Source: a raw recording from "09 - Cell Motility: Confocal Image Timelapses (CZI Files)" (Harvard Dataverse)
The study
Live cells carrying a constitutive red reporter were imaged hourly in hydrogels under three conditions, Control, Stiff and CondMed (inferred: untreated, stiffened gel, conditioned medium), with three gels per condition and three fields per gel, in four sessions. Species, cell type and gel composition are not stated.

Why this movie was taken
It is one of many fields collected for cell tracking, not chosen for any event. CondMed, gel 3, field 1; 10 frames, 1 h apart, labelled hours 15-24; hour 0, treatment timing and dose are unknown. Confocal, 10x/0.30; each panel shows the same 639 µm field, 1.07 µm/pixel. Left (grey): red reporter, maximum projection of 27 planes (nominal step 5.67 µm), so depth is lost. Right: the same signal in red over brightfield (middle plane only), used to track gel drift. Contrast is fixed within the movie; gamma 0.65, brightest parts saturate. Drift in xy and focus is uncorrected; cells may brighten or fade by moving in depth, and lack of red does not mean lack of reporter. Large round brightfield outlines are unidentified.

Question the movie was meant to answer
Do the cells move or change shape over these hours, and how much, apart from motion shared by the whole field?

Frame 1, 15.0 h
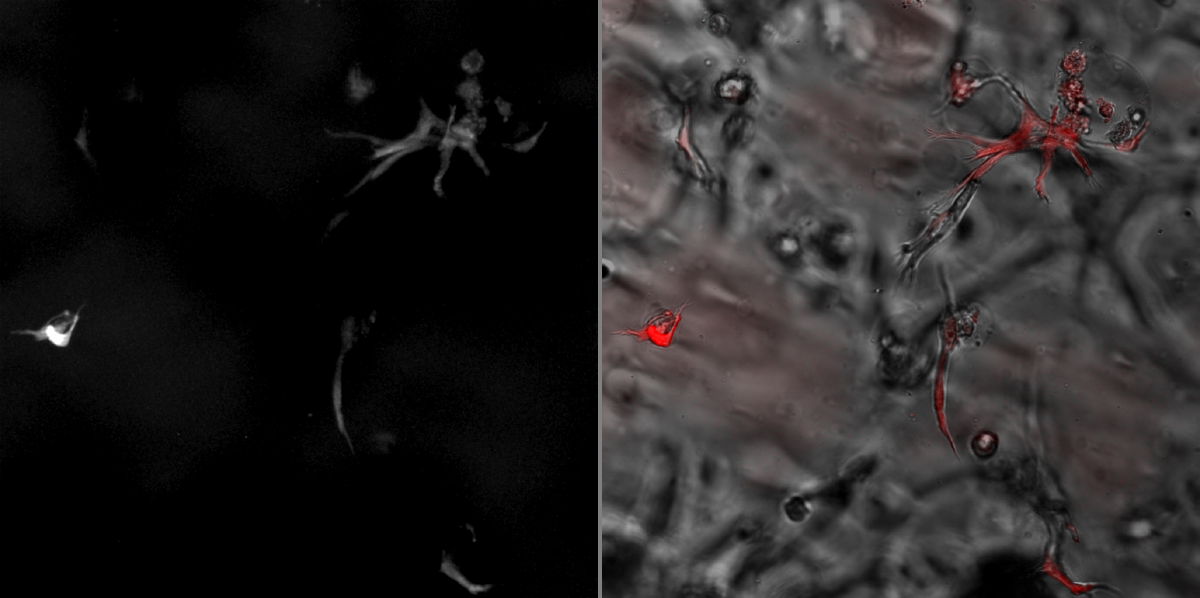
Cells living inside a three-dimensional hydrogel are being tested for whether they move or remodel their shape, here in gels probably given conditioned medium. In other soft 3D matrices, mesenchymal cells push out protrusions by actin polymerisation, grip the network through integrins, and pull the body forward with actomyosin. A dense mesh must also be deformed, cut by proteases or threaded through pores, so a cell can extend and retract arms for hours without moving its body. Secreted factors in conditioned medium could change any of these steps. The constitutive reporter marks the cell, not its activity.

At 15 h the labelled cells are already spread, so they have found adhesion and room to extend. Near the top, a branched cell, or several touching cells, sends tapering arms in several directions, which suggests no single dominant front. A central cell is drawn into a long spindle, while the brightest cell keeps a compact body with thin processes. Granular, rounded bodies beside the branched cell may be dying cells or shed fragments, but one frame cannot say. Dim or unlabelled elongated cells in brightfield show that the reporter misses part of the population. Migration cannot be judged yet; these shapes are the baseline.

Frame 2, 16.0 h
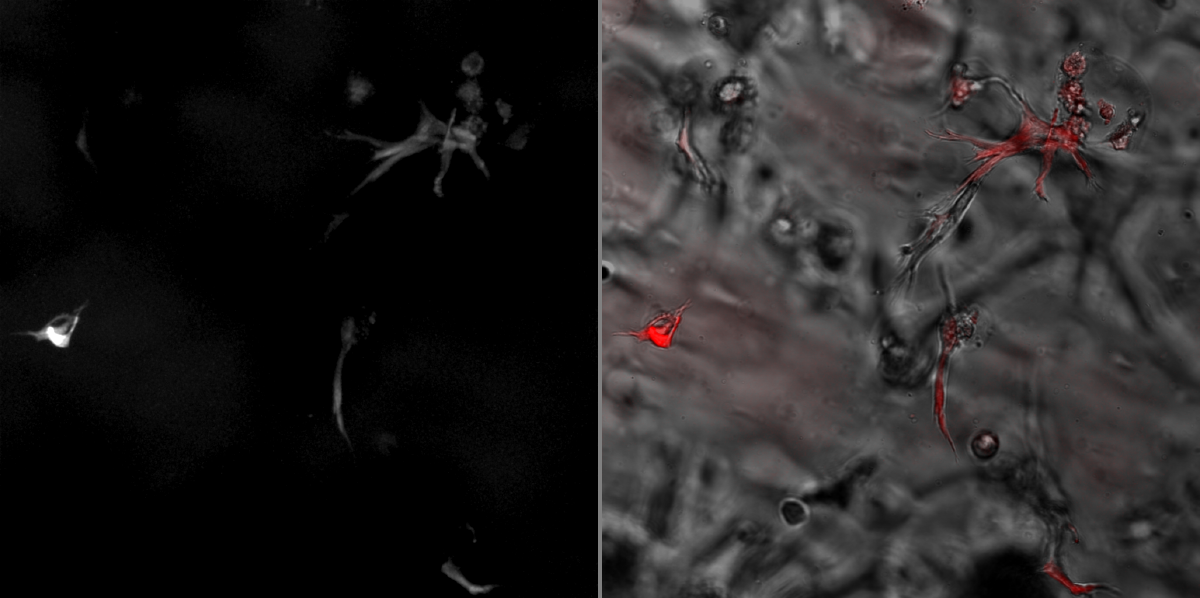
The small labelled body to the right of the branched cell has let go and gathered itself in. Its curved, sickle-like form, about 50 µm long at 15 h, is now a compact patch about 30 µm long, drawn against a granular mass that already lay beside it. Both ends came in, and the body's centre shifted about 10 µm after allowing for gel drift. When adhesions release, actomyosin tension and membrane recoil can shorten a cell well within an hour. Rounding before death or division is possible, but the grainy look comes partly from the neighbouring mass and is no sign of stress by itself. Its reporter falls to about a third, much more than in nearby bodies, so it probably also thinned or moved partly out of depth; brightfield confirms that the shape changed. Only a thin strand in brightfield links it to the branched cell, so it could be a small separate cell or the far end of an arm.

The branched cell keeps its main arms, and the central spindle stays stretched with its body in place. Their anchorage therefore outlasts this hour, with any change at the arm tips too small to call extension. The granular bodies also persist, so they are not short-lived blebs.

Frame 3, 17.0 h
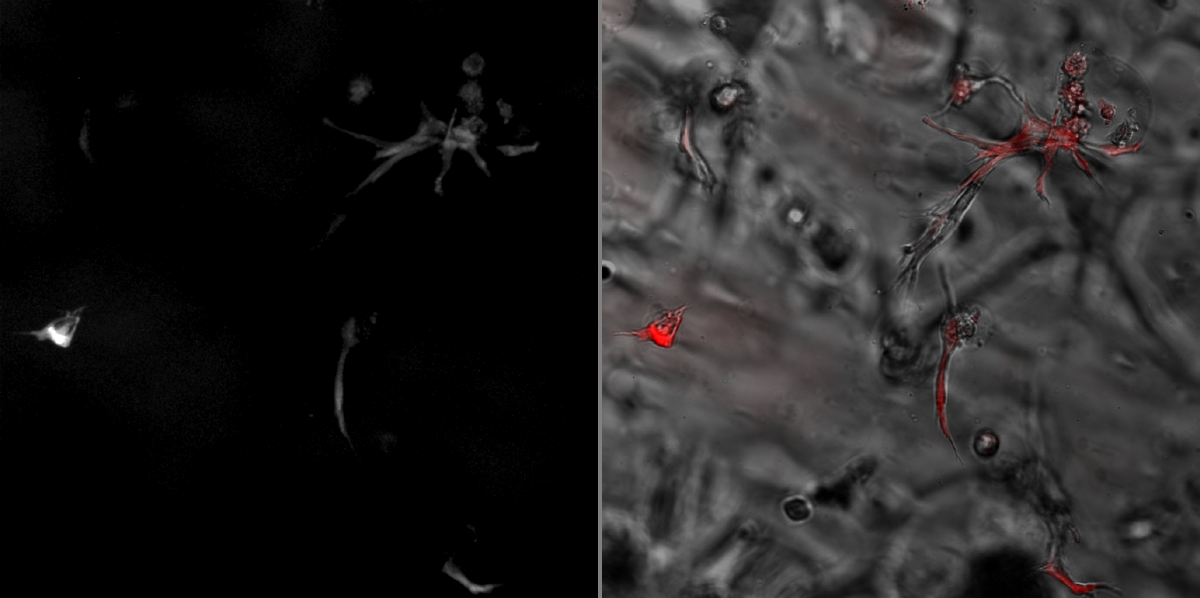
The small labelled body beside the branched cell is stretched out again, so its gathering at 16 h was reversible. It has re-spread at both ends, by roughly 10 µm each way, into a narrow form nearly 50 µm long, and has swung about 10 µm off the granular mass, which stays behind in brightfield. The re-spreading argues against death or division. A labelled gap still separates it from the branched cell, although brightfield shows strands across that gap, so it looks more like a small cell spreading on its own than an arm growing from a fixed base.

On its opposite side, the branched cell swings its upper arm. The two tines seen at 16 h are replaced by one process, and its tip lies roughly 15 µm from the longer tine, more than the small shared drift. It now meets the end of a process from the small neighbouring cell. Actin-driven probing with repeated gripping and release would probably explain both changes.

The brightest cell redistributes its contents: the dim space inside its crescent partly fills, perhaps through rounding or tilting. Its body moves only with the gel, and the central spindle holds its shape. The large cells remodel here without moving their bodies.

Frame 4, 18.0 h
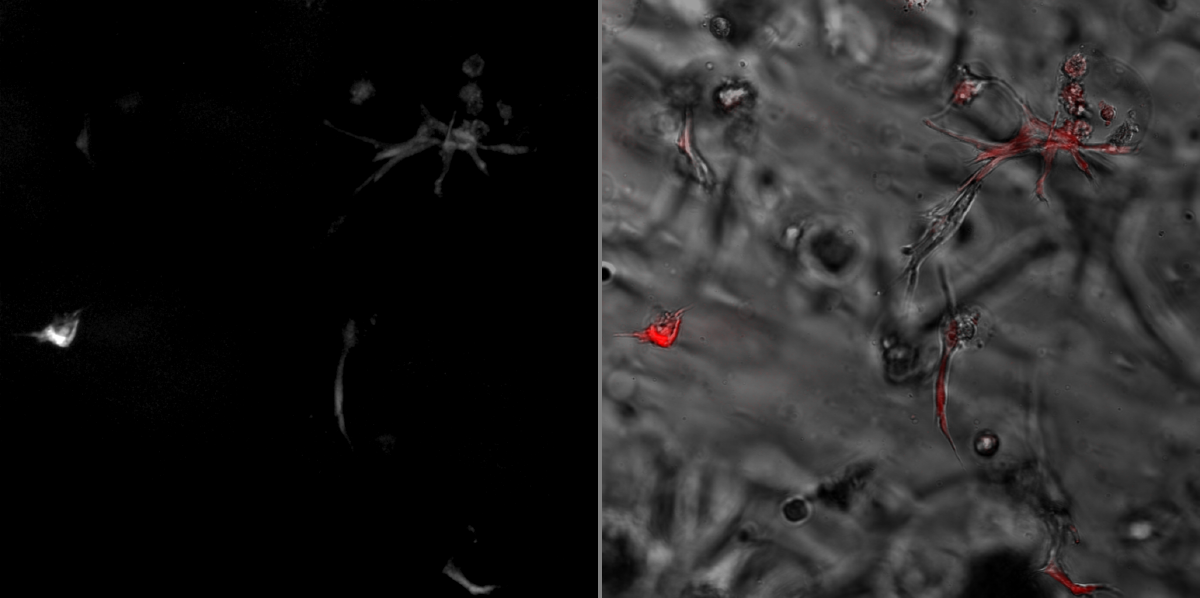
The small labelled body beside the branched cell now stretches toward it. Its inner end has advanced roughly 15 µm and closes the labelled gap seen at 17 h, while the outer end thins and its reporter draws back about 10 µm. The body is at its most drawn out, about 55 µm long and only 10 µm wide, and its centre has moved about 12 µm inward. Forming a new hold on the inner side while the outer grip weakens would do this, probably under actomyosin tension. The join may be a true connection with the branched cell or only overlap in the projection.

On the opposite side, the branched cell's upper arm keeps the single straight form it took at 17 h and its tip holds position, still meeting the small neighbour's process. That arm has therefore found a grip lasting at least an hour.

The small spindle at upper left shows its flank point more broadly again, after it narrowed at 16–17 h. The point was already present at 15 h, so this is a fluctuating lateral protrusion and not a new one. The brightest cell's body and long process stay put, as does the central spindle.

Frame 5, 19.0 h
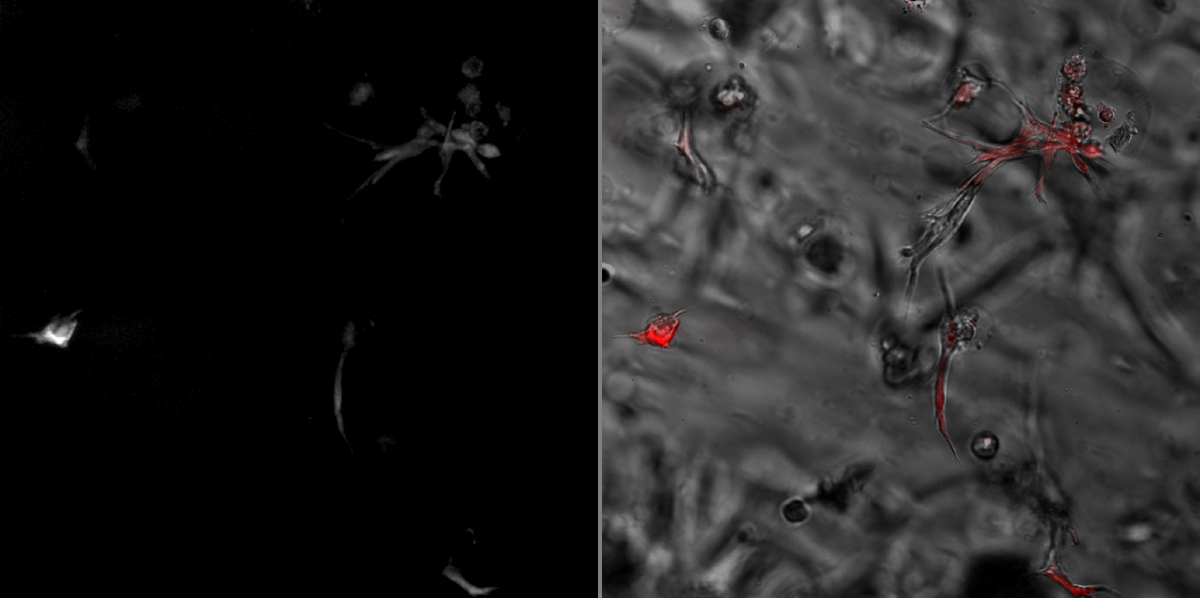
The small labelled body beside the branched cell has let go on its outer side and gathered inward. The taut form seen at 18 h is gone, and its contents now fill a short, thick, brighter oval about 25 by 15 µm against the branched cell, with the outer tip roughly 30 µm further in and the body's centre about 18 µm closer. Loss of the outer grip under actomyosin tension would probably do this, with cytoplasm pooling as the body shortens. At 16 h it gathered at the opposite end, against the granular mass. An arm with a fixed base would always pull in the same way, so contraction toward either end favours a small separate cell, or a detached fragment, crawling back and forth. A swelling moving along a persistent thin arm could look similar. The granular mass stays behind in the gel, so it is a separate structure.

The opposite arm keeps its tip. Its fainter reporter matches dimming across the whole field, so it does not show loss of the arm. The upper-left spindle retains its flank bulge, now slightly more pointed. The brightest cell and central spindle stay anchored, so only the small body has shifted appreciably.

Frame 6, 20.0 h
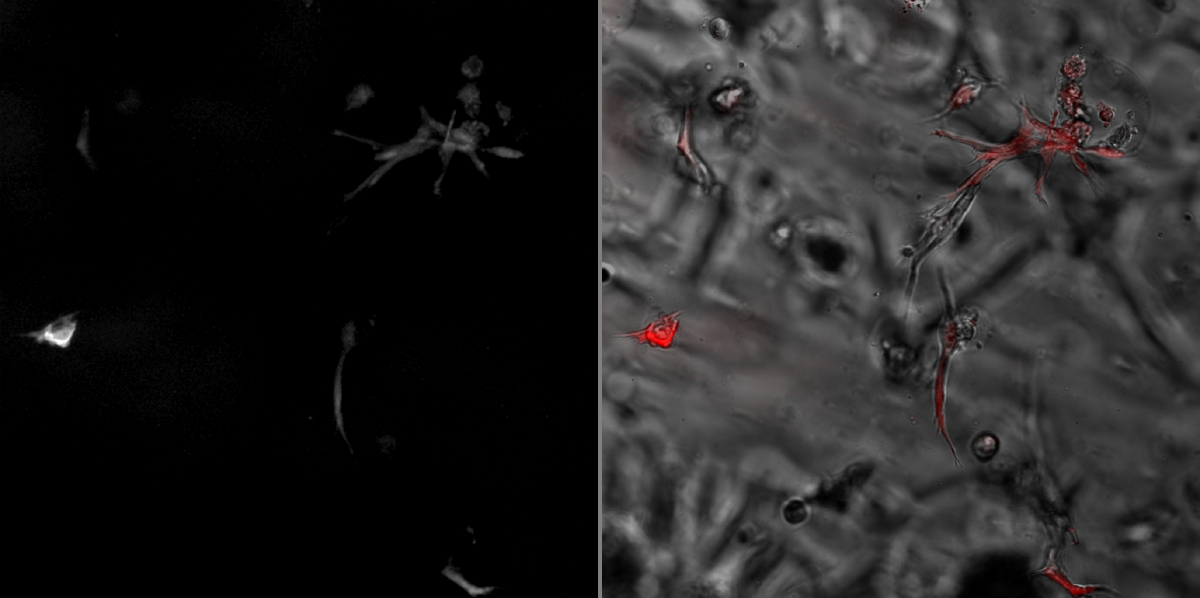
The small body beside the branched cell is stretching outward again. The short, bright oval seen at 19 h has become a thinner form about 45 µm long with its outer tip roughly 25 µm further out, and its centre has moved back about 18 µm. Pooled cytoplasm probably moved outward as actin-driven protrusion found new grip. Repeating the path suggests that a pore, surface or softened track persists there, though matrix structure is not visible.

A link between cells also comes apart. The curved process that arched from the small neighbouring cell to the branched cell was continuous in brightfield through 19 h; now it ends in a stub with a gap before the branched cell. Rupture or release under tension is likely, although part of it could have left focus. In the same hour the branched cell pulls in its upper arm by about 15 µm, losing its meeting point with the neighbour's other process. The field as a whole brightens a little, so reporter returning along the lower arm is not regrowth.

The brightest cell shortens its upper process by about 10 µm, while its body and opposite process stay anchored. The upper-left spindle keeps its flank point. The central spindle holds still.

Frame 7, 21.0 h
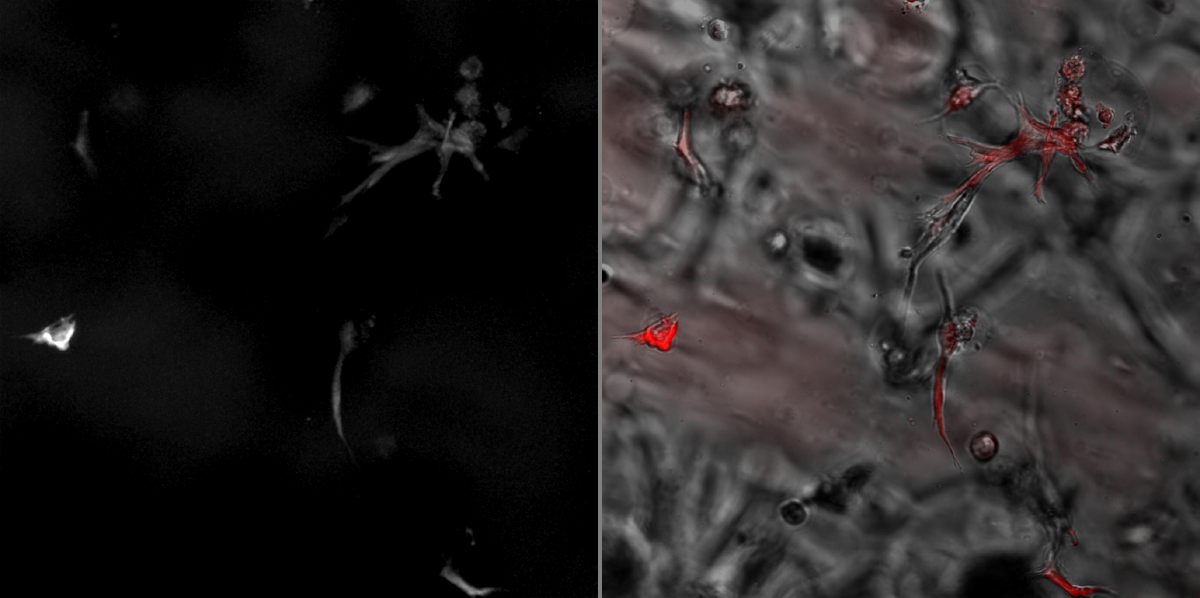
The small body beside the branched cell has let go on its inner side and gathered outward. The end that reached the branched cell at 20 h has drawn back roughly 15–20 µm, leaving a gap, and the body now lies against the granular mass as a dim, tapered patch with its centre 15 µm away. Its reporter drops to about a quarter while the rest of the field brightens, so it probably also spread thin or moved in depth. After gathering inward at 19 h, it now gathers at the opposite end as at 16 h. Alternating grip and release at its two ends, probably under actomyosin tension, fits a separate small cell better than an arm anchored on the branched cell. Loss of an arm leaving a motile fragment is still possible.

The branched cell shortens its upper arm by roughly another 10–15 µm, continuing the withdrawal seen at 20 h. Reporter reappears farther along its lower arm, but brightfield already showed that arm, so this is not new growth.

The brightest cell's upper edge frays into short points while its body shifts little beyond the shared drift. The central spindle stays anchored. The broad new haze is probably out-of-focus background, not increased expression.

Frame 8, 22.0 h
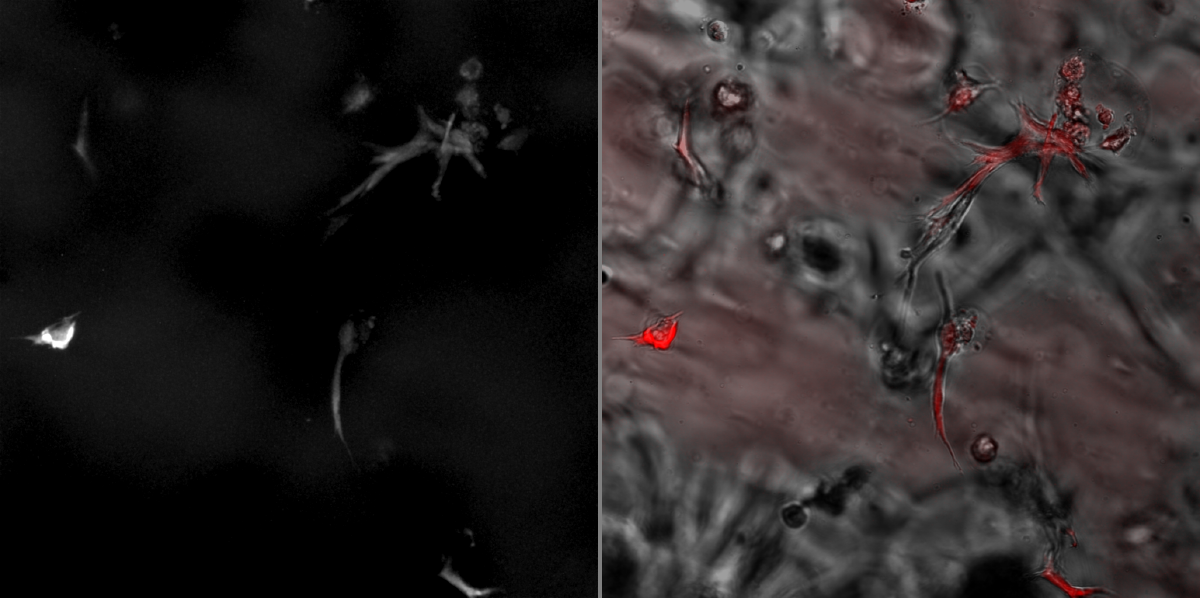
The branched cell goes on pulling in its upper arm, which loses roughly another 10–15 µm and is now a short stub. Withdrawal has therefore run for three hours in small steps, more like gradual loss of grip and resorption of the arm than one elastic recoil.

The small body beside the branched cell stays against the granular mass instead of re-extending: its centre moves only about 2 µm, the smallest shift so far, and the gap to the branched cell persists. Its reporter more than doubles, while nearby labelled bodies brighten much less, so it has probably thickened or come back toward the imaged depth. It is plumper in brightfield and no shorter, which gives no sign of collapse. Holding against this mass could mean adhesion to it or engulfment of debris, but nothing here reports either.

The brightest cell gathers its frayed upper edge into a clearer pointed process, with the tip only a few micrometres further out, and the dim space under that edge opens again. Probing by actin protrusion could do this, as could a slight tilt, because its body barely shifts.

The upper-left spindle shows longer labelled tapers at both ends, but depth could contribute. The central spindle stays anchored. The haze still looks like out-of-focus background.

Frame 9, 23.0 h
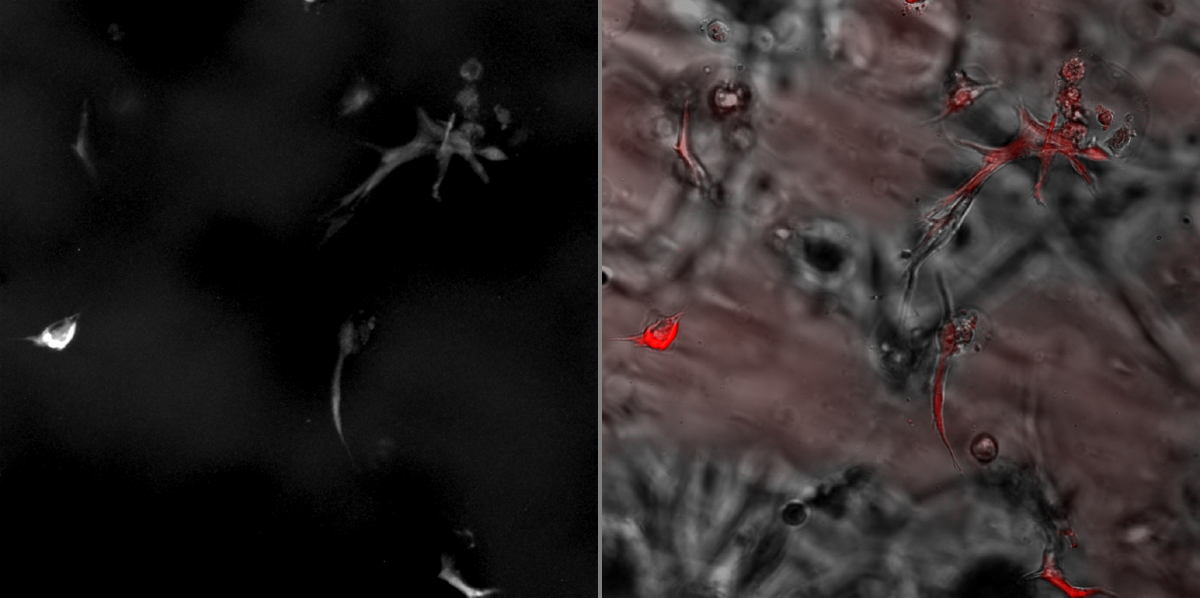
The small body has left the granular mass and moved back toward the branched cell, so its stay there at 21–22 h was a pause and not a collapse. It is now a broad, tapered form about 33 µm long that crosses the earlier gap and meets the branched cell, its centre having travelled about 24 µm, the largest hourly step in this movie. Renewed actin-driven protrusion and grip on the inner side, followed by release outside, would probably carry it. The granular mass stays in place in brightfield with a weak reporter patch of its own, so the body and the mass are separate structures. Because both ends of the body have moved, this looks like crawling by a small cell or fragment. Cytoplasm flowing back along a thin arm of the branched cell could still look the same.

The branched cell's upper arm stops shortening and remains a stub, its tip shifting by only a few micrometres.

The brightest cell keeps its pointed upper process, now a few micrometres longer, and its body moves little beyond the gel. The central spindle and upper-left spindle hold still, so among the labelled cells only the small body is clearly displaced.

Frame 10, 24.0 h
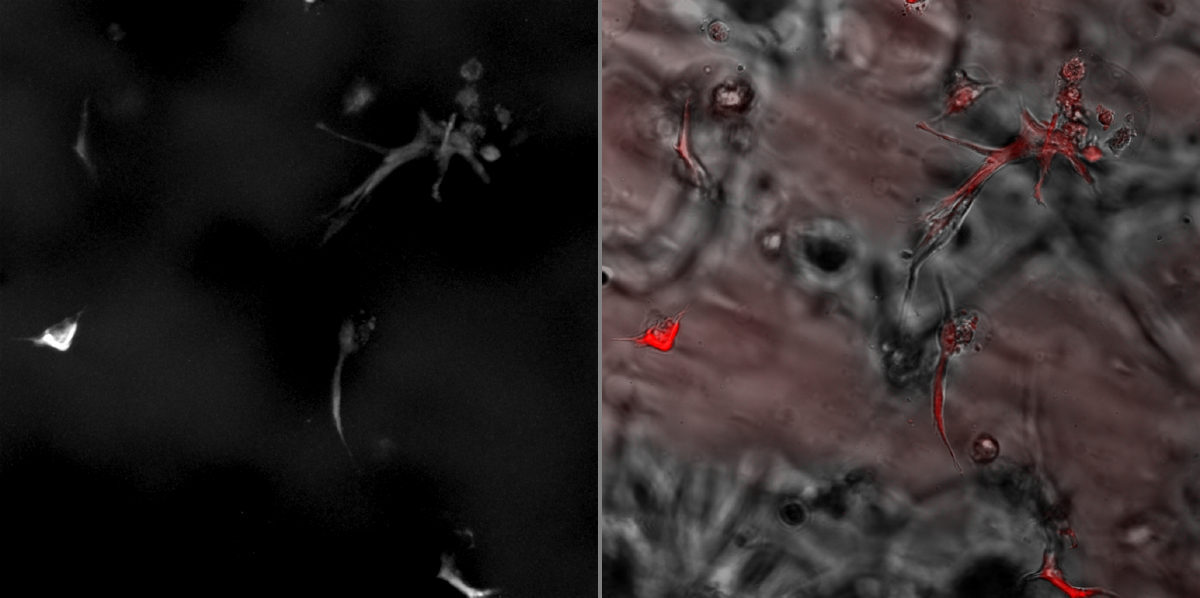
The branched cell sends its upper arm out again, the largest extension seen in this movie. The arm, a short stub at 23 h, now reaches roughly 45–50 µm further as a thin process with a slightly swollen tip, passing just below the small neighbour. That averages about 0.8 µm/min, plausible for actin-driven protrusion. Both the reporter projection and brightfield show it, which makes a simple depth change less likely. The three-hour withdrawal to 22 h was therefore reversible too. The small neighbour's lower-left process is no longer distinct.

On the other side, the small body draws in its outer end and rounds into an oval about 20 µm across against the branched cell, as it did at 19 h, probably after losing its outer grip. It ends about 40 µm from where it began at 15 h, after covering at least 110 µm back and forth.

The brightest cell's crescent sharpens toward a V, by reshaping or tilting, and its upper process lengthens slightly around an almost stationary body. The central spindle stays anchored. Over nine hours the large cells probe and release the gel across tens of micrometres without clear net migration, while the small body, if it is a cell, has moved.

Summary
Most labelled cells are anchored in a 3D gel and reshape by pushing out and withdrawing arms while their bodies stay put. Actin protrusion, integrin grip and actomyosin pulling probably drive this, but the reporter shows only cell shape. At 15 h the cells were already spread.

The exception is a small labelled body beside the branched cell, which shuttles. It gathered outward against a granular mass at 16 and 21–22 h and inward against the branched cell at 19 and 24 h, stretching between these ends at 17–18 and 20 h and moving back inward at 23 h. Because neither end stayed fixed, a small cell or motile fragment fits better than an arm, but thin strands to the branched cell leave its identity open. On the opposite side, the branched cell's upper arm swung at 17 h, shortened in steps at 20–22 h, and re-extended about 45–50 µm between 23 and 24 h. A thin bridge from the small neighbour to the branched cell broke between 19 and 20 h. The brightest cell's interior partly filled and reopened, partly perhaps by tilting. The upper-left spindle kept a fluctuating flank point, and the central spindle held its shape throughout.

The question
The movie answers partly. Shape change is clear: arms lengthened or shortened by about 10–50 µm within an hour, best seen at 15–21 h and 22–24 h, and often in both reporter and brightfield. Net migration of the large cells is not evident: after removing about 7 µm of shared drift, the brightest cell moved about 5 µm over nine hours, and the branched cell and central spindle kept their places. The small body moved up to 24 µm in an hour, covered about 110 µm and ended about 40 µm inward; this counts as migration only if it is a cell. Slow creep of a few micrometres, movement in depth and excursions shorter than an hour would be missed. Reporter dimming to 19–20 h and the later haze also occur in a control field and another field of this gel, so they are imaging effects and not changes in the cells. Few labelled cells in one field cannot settle population motility or any effect of conditioned medium.

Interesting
1. The small body runs back and forth along one path, contracting at alternate ends. It could be a small cell, or an anucleate fragment: in fibrosarcoma cells in synthetic gels, detached protrusions can migrate without a nucleus [PMC3857815]. Cytoplasm shuttling along a thin arm is a third possibility. I am confident of the to-and-fro movement, not of a rhythm, because hourly sampling can distort timing. A nuclear label and a membrane marker imaged every 2–5 minutes would decide; myosin or protease inhibitors would test the mechanism.

2. The small neighbour's curved process, which bridged to the branched cell until 19 h, is broken at 20 h, in the hour when the branched cell's upper arm begins to shorten. By 24 h that arm passes close below the neighbour again. Loss of shared tension or contact could link these, but confidence is low. Two-colour labelling, cadherin staining and laser cutting of one process could test it.

3. Labelled granular bodies persist beside the branched cell, inside a large round outline, for all nine hours, and similar bodies in round outlines occur in a control field, so they are not specific to this condition. They could be dying cells, retained fragments or rounded cells. Viability dye, annexin V and nuclear staining would distinguish these.

